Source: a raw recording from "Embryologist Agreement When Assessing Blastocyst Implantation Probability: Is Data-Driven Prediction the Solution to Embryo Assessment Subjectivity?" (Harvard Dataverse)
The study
143 time-lapse recordings, each of one human IVF embryo. The deposit's spreadsheets show that embryologists and a model graded the videos for implantation probability, and that three embryologists gave morphology scores. There are no treatment or control groups.

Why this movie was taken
It is one recording of the collection, which was made to compare assessments of embryos; it was not chosen for a particular event, and its grade and outcome are not given. One living embryo lies in a round culture microwell of a time-lapse incubator (EmbryoScope-type, inferred). Grey is label-free transmitted light at one focal plane, so parts out of that plane are blurred or unseen; the large ring is the well wall. 466 frames, about 15 min apart, from 0.6 to 117.1 h on the instrument's clock (zero inferred to be insemination); frame 100 = 25.4 h, 200 = 50.4 h, 300 = 75.4 h, 400 = 100.5 h. No stimulus or treatment is recorded; insemination method and culture conditions are unknown. Pixel size is not recorded. Made from compressed video, shrunk to 360 px, corner labels blanked, one fixed contrast, no registration. Abrupt whole-field changes of position, focus or brightness are probably instrumental or from dish handling.

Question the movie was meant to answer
How does this embryo's appearance change over the recording, when do visible changes occur, and what could an assessor use to grade it?

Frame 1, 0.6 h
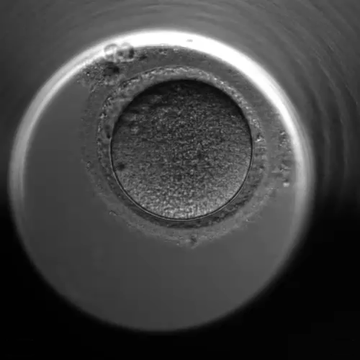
The egg is still a single cell, probably at the very start of fertilization, since 0.6 h is counted from the inferred insemination. Its cytoplasm is evenly granular, the texture of packed organelles and vesicles, inside a smooth, round membrane. No pronuclei are visible, as expected this early, so the frame cannot show whether a sperm has entered. The cell nearly fills the zona pellucida, the glycoprotein shell around it, leaving little perivitelline space, and I cannot identify a polar body with confidence. The granular material and few round bodies outside the zona are probably leftover cumulus-corona cells. Loading this soon would fit sperm injection, but that is a guess.

In human embryos generally, sperm-triggered calcium oscillations restart meiosis, a second polar body is expelled, and two pronuclei form and later break down before first cleavage at about a day. Early divisions split the cytoplasm without growth, using maternal stores, until the embryonic genome takes over around the four- to eight-cell stage. The cells then compact and pump fluid into a blastocyst cavity, separating trophectoderm from inner cell mass.

The recording tests how far and how regularly this embryo follows that programme: pronuclei, division timing, symmetry, fragmentation and blastocyst quality are what an assessor could grade.

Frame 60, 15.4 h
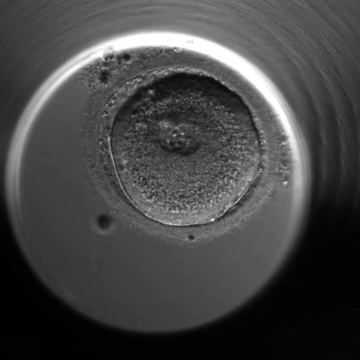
The egg has activated and become a pronuclear-stage zygote. Between 2.6 and 3.1 h a small round body bulges from the cell's edge and separates beneath the zona. Because it emerges from the cell surface rather than drifting in, it is probably the second polar body, marking the end of meiosis. By 8.1 h the cell is slightly broader and less perfectly round, perhaps because its cortex has been remodelled.

A faint central disturbance at 10.4 h becomes a distinct nuclear complex by 12.9 h, with clustered bodies inside that are probably nucleolar precursors. It looks like two pronuclei pressed together, but they overlap, so I cannot firmly count two, and one pronucleus from activation without sperm remains possible. The complex shifts in orientation by 15.4 h.

Meanwhile granules withdraw from the cortex, leaving a clear rim. In human zygotes generally, microtubules from the sperm centrosome help draw the pronuclei together and gather organelles around them. Pronuclear number and nucleolar pattern are now gradable.

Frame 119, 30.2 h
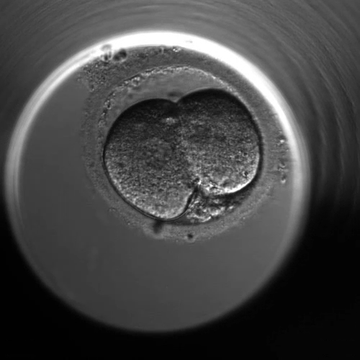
The zygote has completed its first mitosis and is now a two-cell embryo. Through 22.6 h the pronuclear complex persists and moves slightly inward, and its nucleolar precursors look fewer and larger, probably through fusion. By 25.2 h the complex is gone, so the envelopes have probably broken down for spindle assembly; granules have spread back into the clear cortex and the cell is rounder, fitting mitotic entry.

By 27.7 h an actomyosin ring, inferred, has split the cytoplasm into two similar cells, with membrane strands in the cleft and fine threads reaching toward the zona. By 30.2 h the cells have flattened together, probably as cortical tension relaxes and adhesion spreads. Small bodies now crowd one end of the cleft, probably cytoplasmic fragments shed around cleavage, perhaps with polar-body remnants.

Cleavage timing is ordinary for human embryos; near-even size favours it, while fragmentation would count against it. No daughter nuclei can be confirmed.

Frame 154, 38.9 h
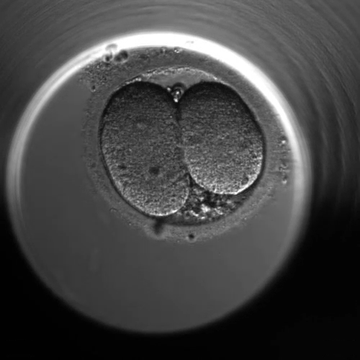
The two-cell embryo has passed through interphase and is probably now entering its second mitosis. Daughter nuclei, which could not be confirmed before, are visible by 31.7 h as envelopes re-form, and by 33.2 h one cell has a clear nucleus containing several nucleolar precursors. The other cell shows two adjoining nuclear outlines at 34.7 and 35.9 h; this could be binucleation, a lobed nucleus or overlap in a single plane, and true multinucleation would lower its grade.

The nucleus of the first cell disappears between 35.9 and 37.4 h, while its neighbour's remains faintly visible until after 37.4 h. Envelope breakdown is the likely cause, slightly out of step, as sister cells often are; loss of focus is less likely because the cytoplasm stays sharp. Both cells are now elongated, but neither has a furrow.

A small body emerges in the opposite notch by 33.2 h, probably a polar body or fragment, and the fragment cluster persists.

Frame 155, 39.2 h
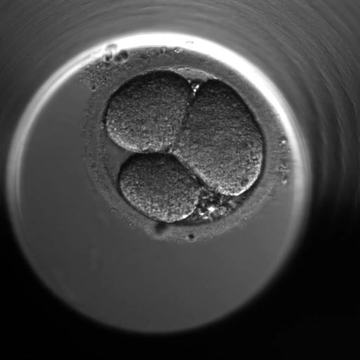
The embryo has reached three cells: one of the two blastomeres has gone through cytokinesis within about 15 minutes, while its sister is still undivided. This confirms the earlier inference of mitosis, and the dividing cell was probably already near anaphase at 38.9 h. Its furrow cuts across its long axis, consistent with a spindle lying lengthwise and an actomyosin ring tightening around the middle, though neither is visible. The daughters have rounded, opening a gap beneath the zona at the cleft. They look separate in this plane, but a thin midbody bridge could remain.

The undivided sister is elongated with no clear nucleus, so it is probably in mitosis and slightly behind, making three cells a likely transient stage. The two-cell stage lasted about 12 h, usual for human embryos. One daughter looks somewhat smaller, which could be true asymmetry or tilt. One daughter now crowds the small body in the notch, and the fragments persist without an obvious increase.

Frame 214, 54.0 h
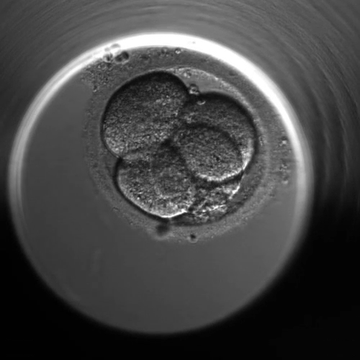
The embryo has completed its second round of cleavage and then settled into a long four-cell interphase. The lagging sister had divided by 39.4 h, one frame after the first, so the two cell cycles were only about 15 minutes out of step and the three-cell stage was indeed transient. Its daughters lie at different depths. The oval between them is probably their overlap rather than an extra small cell, and a faint arc crossing a neighbouring blastomere may be the deeper daughter's edge. This would fit a roughly tetrahedral arrangement, usual when the two spindles lie at an angle.

The cells shift against one another for about an hour, then flatten together. Pale areas at 46.7 and 51.5 h are probably interphase nuclei, and one persists faintly at 54.0 h. In human embryos generally, zygotic transcription rises around this stage, but these frames cannot show it.

Close synchrony in this round would favour the grade. No fifth cell is evident by 54.0 h, which is not clearly delayed. Overlap limits size grading, and the fragments persist without clear increase.

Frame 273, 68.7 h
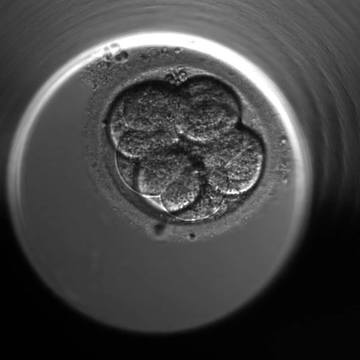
The embryo has gone through its third round of cleavage, reaching about eight cells, though overlap prevents a firm count. One blastomere divides by 54.5 h, opening a new notch beneath the zona, and the deeper cell beside it follows by about 56.7 h. Two large blastomeres then stay whole for another eight hours: the largest divides between 64.5 and 64.7 h, and the one beside the fragments probably last, near 66.0 h. The outline crossing that last cell before then is probably a deeper neighbour.

Divisions therefore spread over about 11.5 h in two pairs, each probably the daughters of one two-cell blastomere, so the difference may be inherited by lineage. Unequal cytoplasm, checkpoint delays or the shift to embryonic gene control could contribute, but none is visible. In one clinical series the step from five to eight cells averaged 10–11.5 h in embryos that made usable blastocysts and about 22 h in the others (PMC4074839), so this spread should cost little.

At 68.7 h the smaller cells still have distinct, rounded borders, so compaction is not evident. One small cell-like body near the persistent fragments may be a small blastomere or a large fragment. Small bodies cluster again in the outer notch, probably polar bodies or fragments displaced by the moving cells.

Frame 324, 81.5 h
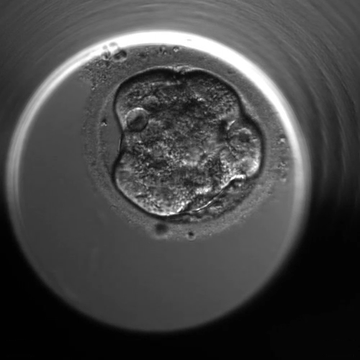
The embryo is compacting into a morula. Between 70.8 and 73.0 h neighbouring blastomeres flatten against each other, one contact becoming straight while a central gap remains. Borders fade from 75.3 h, and most change falls after 77.3 h: the central gap is lost, and by 81.5 h individual cells merge visually into one mass, though they have not fused. In human and mouse embryos, E-cadherin holds the contacts while actomyosin tension at the outer surface pulls cells together; that is probably the cause here.

One peripheral cell, lying flat along its granular neighbour at 77.5 h, is left bulging outside when that neighbour moves into the mass between 79.0 and 79.3 h, and is itself drawn against the mass by 81.5 h. It contains sharply bounded round bodies from about 75 h, probably vacuoles, and a similar body appears at the opposite edge by 78.3 h; nuclei or engulfed fragments are alternatives. Vacuoles would lower the grade.

As the mass retracts from parts of the zona, the persistent fragments are left outside it. Compaction timing is ordinary and apparently near-complete. Fourth-round divisions may be hidden, since cells can no longer be counted.

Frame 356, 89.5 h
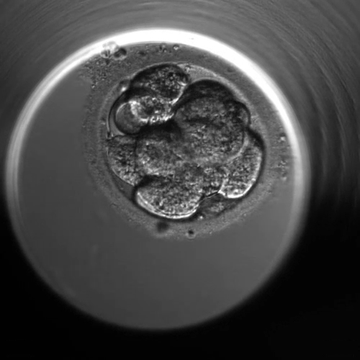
The embryo is losing its compaction: cells that had merged into a smooth mass are rounding up and their borders are reappearing. Broad lobes begin to bulge by 84.3–85.5 h. Between 86.5 and 86.8 h one smooth lobe is replaced by two smaller rounded cells with a deep cleft, and by 89.5 h several rounded cells stand apart, some pressing back against the zona. My earlier "near-complete" compaction was therefore temporary or only partial.

A wave of fourth-round mitoses is a likely cause, since dividing cells stiffen their cortex and loosen their contacts; weakened adhesion or outer tension is the alternative. Supporting division, the change at 86.8 h is as abrupt as the earlier cleavages, and the large vacuole-bearing lobe of 88.3 h appears as two cells by 89.3 h, though rearrangement could look similar. One of the new cells is drawn back among its neighbours by about 88.5 h.

The sharply bounded body in that lobe persists and looks larger from 88 h, favouring a fluid vacuole over a nucleus. Fragments remain outside the cells. No blastocyst cavity is visible. Brief decompaction can be reversible, but with the vacuole it would probably lower the grade unless the cells recompact.

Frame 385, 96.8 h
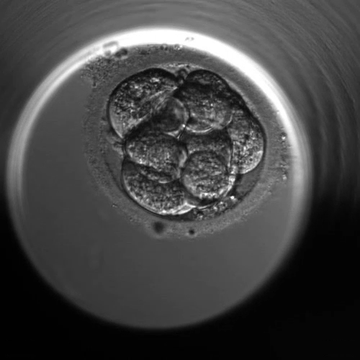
The embryo recompacts, then loosens again, so its cells can pull together but do not hold the compacted state. From 90.8 to 93.3 h a protruding peripheral cell is drawn in, clefts close and borders fade across most of the mass, as renewed adhesion and outer-surface tension would produce. Borders begin to return by 94.3 h, and by 96.8 h rounded cells meet at sharp contacts with small gaps between them.

A second, embryo-wide loosening makes unstable adhesion or tension more plausible than a single mitotic wave. Asynchronous fourth-round divisions could still contribute: the cells are unequal, but overlap prevents a count.

One large cell stays outside the recompacted mass, so an assessor could call this a partially compacted morula (PMC10772106). A small sharply bounded body inside that cell, probably a vacuole, is clear at 93.3–94.3 h and indistinct by 96.8 h, perhaps only out of focus. A larger, smooth sphere where that cell meets the mass is sharp by 93.3 h and still domed at 96.8 h; it could be a second vacuole, trapped fluid or a cell.

No blastocyst cavity is visible; lasting compaction normally precedes one, so this instability would probably lower the grade.

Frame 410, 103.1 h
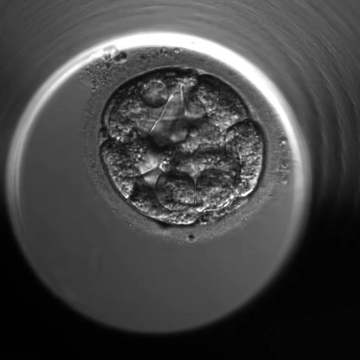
The embryo is probably starting to cavitate: its outer cells spread and flatten against the zona while clear, granule-free pockets open between cells. A small wedge beside the vacuole-bearing cell at 99.8 h widens between 101.1 and 103.1 h, bordered by thin, straight membranes that look stretched, and a second pocket appears among the cells nearby. In mammalian embryos generally, outer cells seal with tight junctions and pump sodium inward; water follows, opening small lumens that later merge. Gaps left by loose packing remain possible until one cavity grows steadily.

Cell division probably contributes: the large rounded cell near the fragments at 99.8 h is replaced by smaller outlines by 101.1 h, although rearrangement could look similar.

The smooth dome of 96.8 h becomes a sharply bounded, nearly granule-free sphere by 98.3 h and persists, so it is more likely a large vacuole or trapped fluid than an ordinary granular cell, and is distinct from the smaller body seen earlier. Cavitation now would be ordinary timing and would soften the earlier pessimism, but no inner cell mass is distinguishable.

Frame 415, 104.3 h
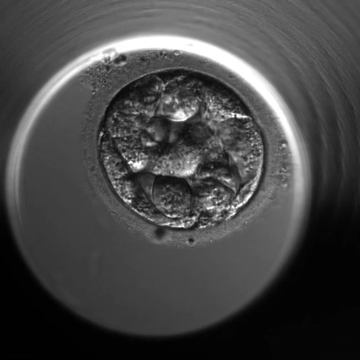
The embryo is sealing its outer layer while fluid collects inside, which strengthens the case for early cavitation. The outer cells spread along the zona: clefts that still notched the outline at 103.1 h become shallow by 103.8 h and are almost gone by 104.3 h, leaving a nearly continuous, smooth rim. Rising internal pressure and spreading junctions between future trophectoderm cells would both do this, though the junctions themselves cannot be seen.

Inside, the clear wedge beside the vacuole is reshaped rather than steadily enlarged. A rounded body with a sharp inner edge projects into it by 104.1 h, either a cell bulging inward or a separate fluid pocket. New thin-walled clear spaces open on the opposite side of the embryo by 104.1 h, and the pocket beside the rounded inner cell persists. Fluid is therefore probably gathering at several sites that have not yet merged into one cavity.

The vacuole is less distinct by 104.3 h, perhaps shrinking or leaving focus. No inner cell mass can be graded yet.

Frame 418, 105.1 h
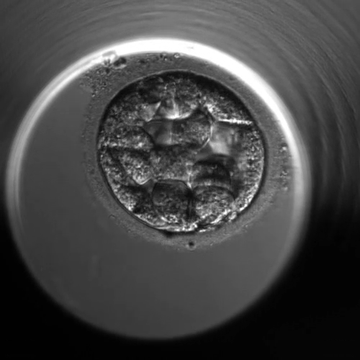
The embryo is probably redistributing fluid between small internal lumens as cavitation goes on, and it may be starting to swell, since it spans about 1.5–2% more at 105.1 h than at 104.3 h. By 104.8 h a granule-free space has opened between the outer cells and a rounded inner cell, and it is broader at 105.1 h. The neighbouring pocket becomes a clear chamber with thin, taut borders. Meanwhile the wedge beside the lower rounded cell shrinks to a narrow gap.

In mouse embryos, pressurised microlumens exchange fluid until one dominates (PMC8445475), and the same process could explain this opposite growth and loss. Cells rolling through the focal plane could contribute, since several inner borders sharpen together at 104.8 h.

The body bulging inward beside the vacuole looks granular behind its bright edge, favouring a cell over the separate fluid pocket I left open. The outer rim stays smooth and close to the zona, so the outer layer is probably holding. Several rounded cells remain inside, but they do not form a cohesive inner cell mass that could be graded.

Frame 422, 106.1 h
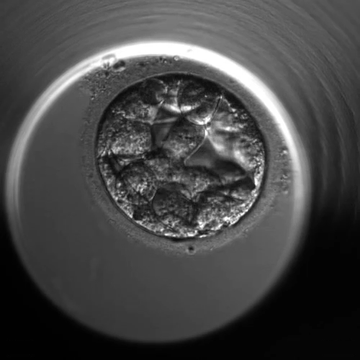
The embryo is concentrating fluid in one lumen while its cells keep reshaping around it, which further favours true cavitation over loose packing. The clear space beside the rounded inner cell extends deeper between 105.3 and 106.1 h, with straight, taut borders. The domed cells beneath it flatten, and the chamber on the other side of that inner cell narrows. This fits fluid passing to a dominant lumen, although cell movement through the focal plane could give part of the effect.

An outer cell bordering the lumen probably divides. Its straight inner edge bows into the lumen by 105.8 h, as mitotic rounding would cause, and by 106.1 h a smaller bulging cell and a new border reaching the zona replace it. Simple retraction, or a neighbour shifting into the plane, remains possible.

The embryo spans about 2% more than at 105.1 h, in more than one direction, so slight net swelling is continuing and the outer layer is probably holding some pressure. The rim stays continuous; a gradable inner cell mass is still absent.

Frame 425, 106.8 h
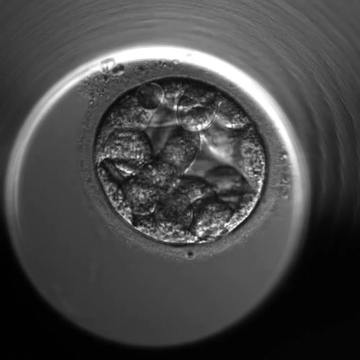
The embryo keeps its main lumen, but the cells around it are rounding into the fluid, so this interval is mainly reshaping. The rounded inner cell's straight edge on the lumen holds through 106.6 h and then bows outward by 106.8 h, and a dome reappears on the lumen floor from 106.3 h. The flattening I read as fluid concentrating there was therefore partly reversible. The embryo still spans about 1% more than at 106.1 h, which argues against net fluid loss; rising cortical tension, or fluid moving between lumens, could let the cells round up, and movement through the focal plane could add to the effect.

The outer cell against the zona now forms a thin granular crescent beside the lumen, as a future trophectoderm cell would. On either side of the new border above it, two cells bulge separately by 106.8 h, which fits the suspected division without proving it.

A smooth, sharply bounded body under the zona becomes clearer, perhaps a vacuole or small cell. The many loose, rounded cells still form no gradable inner cell mass.

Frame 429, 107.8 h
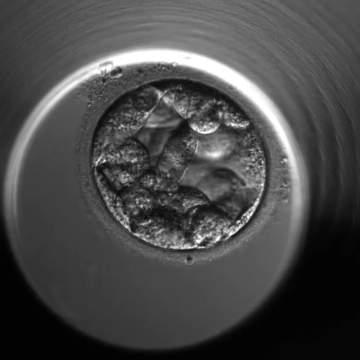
The embryo keeps expanding slowly, with fluid stretching its walls again. The outer layer spans perhaps 1–2% more than at 106.8 h, bringing the swelling since 104.3 h to roughly 5–7%, now clear of measurement error. The inner cell's edge on the main lumen straightens and the cell elongates, while the neighbouring chamber opens into a wider, taut-sided space. The rounding at 106.8 h was therefore temporary, as expected if fluid pressure and cortical tension fluctuate while the outer layer holds.

The outer cell above these chambers stays rounded through 107.6 h, then by 107.8 h a flatter, straight-edged part and a smaller dome replace it. Cytokinesis is likely, though a deeper neighbour coming into focus could look similar. If so, the division I suspected at 106.1 h was probably this cell rounding up or a neighbour shifting, because two divisions so close together are implausible.

The sharply bounded body under the zona has only a dim inner border at 107.1 and 107.8 h but a clear one between, so it is drifting in and out of focus rather than collapsing. The inner cells remain too loose to grade as an inner cell mass.

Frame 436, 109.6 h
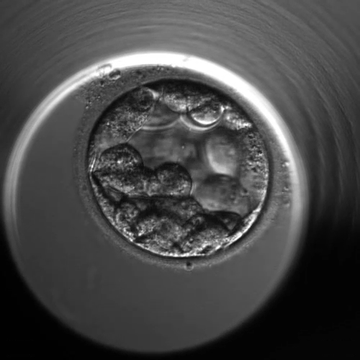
The embryo has become a blastocyst with one dominant cavity, because the inner cell that divided its two main lumens has let go of the roof. That cell still bridges them at 108.1 h. By 108.3 h its upper end has pulled free and it has shortened, and by 108.8 h it is round and the two fluid spaces are continuous in this plane. Rising fluid pressure probably overcame its remaining adhesion, after which cortical tension rounded it up. Mitotic rounding is an alternative, but no division follows.

The released cell then settles against its neighbours, and by 109.6 h several cells sit together on one side of the cavity. This is the first plausible inner cell mass, though still loose and lumpy, and a cell's position alone does not prove its fate.

The outer layer now spans about 4–5% more than at 107.8 h, clearer swelling than before, so it is sealed well enough to hold pressure. An assessor could now start grading expansion; the few, uneven outer cells would probably limit the trophectoderm score.

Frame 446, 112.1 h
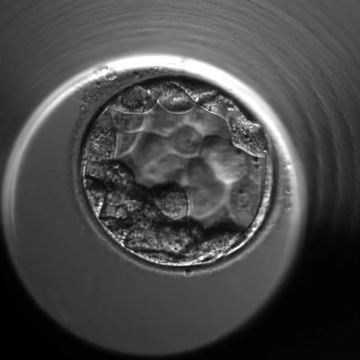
The blastocyst is expanding steadily while its outer cells stretch into a thinner trophectoderm sheet. It spans about 6–7% more than at 109.6 h, roughly 20% more volume if spherical, so fluid pumping is probably outpacing leakage, and the zona is visibly thinning as it is stretched from inside.

A domed, out-of-plane cell on the cavity wall broadens by 110.1 h and is replaced at 110.3 h by two cells with a clear border between them, most likely cytokinesis. Both daughters persist, then flatten into angular outlines as the wall stretches. By 112.1 h other polygonal cells line the cavity face-on, so my "few" outer cells was an underestimate from one plane, although cell size remains uneven.

Where the smooth body lay under the zona, a granular rounded cell domes into the cavity by 110.3 h and then partly flattens. Another granular outer cell abruptly gathers into a compact, sharply bordered mass between 111.6 and 112.1 h, through mitotic rounding or retraction; the wall beside it now looks thin.

The inner cells sink into a lower, denser group with fewer distinct domes. This strengthens the case for an inner cell mass, but its dark, irregular outline still makes it hard to grade.

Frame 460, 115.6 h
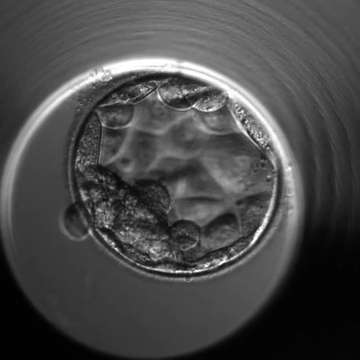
The blastocyst keeps expanding and may have begun to herniate through its zona, the first step of hatching. It spans about 5–6% more than at 112.1 h, roughly 17% more volume if spherical, so fluid gain still outpaces leakage, and the zona has thinned to roughly half its width before swelling. A cell-sized body appears outside the zona beside the inner cell group between 112.8 and 113.1 h, first as a flat cap, then two-lobed at 113.3–113.6 h, and swells to a sphere by 115.1 h without leaving its place. It could be outer-cell material pushed through a local breach, although no neck is resolved and a loose cell carried into view and stuck to the zona could look similar.

The granular outer cell that had gathered up re-spreads without visibly dividing, becoming a thin crescent by 115.6 h. This favours temporary retraction over mitosis and suggests the wall stayed sealed while being stretched.

The inner cells draw together into a denser, smoother-edged mass, strengthening its identity as inner cell mass. A domed cell and a small rounded cell still protrude from it, so its cohesion remains incomplete. Expansion is now clearly gradable.

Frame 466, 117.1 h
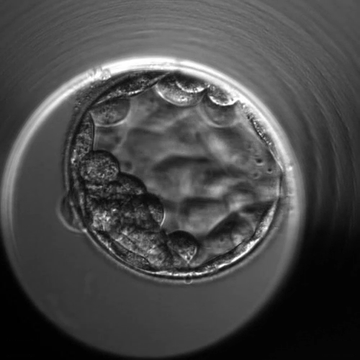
The blastocyst is still expanding slowly while its inner cell mass loosens again. It spans perhaps 2–4% more than at 115.6 h, and the granular outer cell opposite the inner cells has thinned further, so the trophectoderm is still holding pressure.

By 115.8 h two small rounded cells stand where one dome protruded from the inner mass, probably cytokinesis, though a hidden cell popping out is possible. The cell farther into the cavity is drawn back by 116.3 h, showing that adhesion can still recapture it. Another cell then rounds up beside the wall, and by 117.1 h several domes replace the smoother edge I described, so that compaction was temporary.

The body outside the zona swings outward and flattens back while staying at nearly the same place. That persistence fits attachment, but with no neck visible, a small hernia through the zona and a loose cell stuck to it both remain possible.

The recording ends with a well-expanded blastocyst: expansion would favour the grade, whereas the lumpy inner mass, uneven trophectoderm and earlier decompaction would probably lower it.

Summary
This embryo turned one large egg into a fluid-filled blastocyst, first by dividing without growth and then by sealing an outer layer and inflating it. A probable second polar body emerged by 3.1 h. A nuclear complex, probably two pronuclei, appeared by 12.9 h and was gone by 25.2 h. The zygote was two cells by 27.7 h, three at 39.2 h and four by 39.4 h. The third round came in two pairs, near 54.5 and 56.7 h and near 64.7 and 66.0 h, giving about eight cells. The cells compacted by 81.5 h, came apart by 89.5 h, recompacted by 93.3 h and loosened again by 96.8 h. From about 101 h small fluid pockets opened, shrank and regrew between the cells while the outer rim smoothed, probably through ion pumping behind tight junctions, as known in other mammalian embryos. Slow swelling began near 104.6 h. At 108.3–108.8 h a bridging cell let go and one cavity dominated. Fluid pressure then stretched the wall: the embryo widened by about a fifth between 107.8 and 117.1 h, the trophectoderm flattened, the zona thinned, and a lumpy group of inner cells, probably the inner cell mass, remained on one side.

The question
The movie answers this partly. What changed, and when, is clear: one cell at 0.6 h, four at 54.0 h, early fluid pockets at 103.1 h, several lumens among loose cells at 106.8 h and an expanded blastocyst at 117.1 h. An assessor could credit ordinary early timing, a closely synchronous second round, similar two-cell sizes and strong expansion. Fragments, a possible binucleate cell (34.7–35.9 h), decompaction with an excluded cell, a probable vacuole, uneven trophectoderm and a loose inner mass would count against it. The 11.5 h third round is near the 10–11.5 h average reported for embryos making usable blastocysts (PMC4074839), so it should cost little. Pronuclear number, late cell counts, cell fate and whether the body outside the zona from 113.1 h is early herniation stay uncertain in one focal plane. The movie cannot show chromosomes, this embryo's actual grade or whether it would implant.

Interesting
First, the cells compacted twice without holding it, yet still formed a sealed blastocyst. Outer-layer sealing may therefore need less cohesion than the whole mass shows. I am confident of the shape changes but not the cause; live E-cadherin and myosin imaging in donated research embryos, with adhesion or tension perturbed, would test it.

Second, the main lumens joined when one cell released the roof, then rounded up. Pressure may rupture adhesions and so choose the dominant cavity. I am fairly sure of the release, less of its cause; three-dimensional imaging with pressure measurement, or slowed ion pumping, could tell pressure from mitotic rounding.

Third, smooth, sharply bounded bodies appeared in outer cells from about 75 h, and one large sphere could be followed from about 93 to 109 h, until a granular rounded cell took its place by 110.3 h. It could be a vacuole, a lumen trapped between cells, or a small cell seen out of focus. My confidence is low to moderate; membrane dye and a fluid tracer, imaged through depth, would distinguish these.

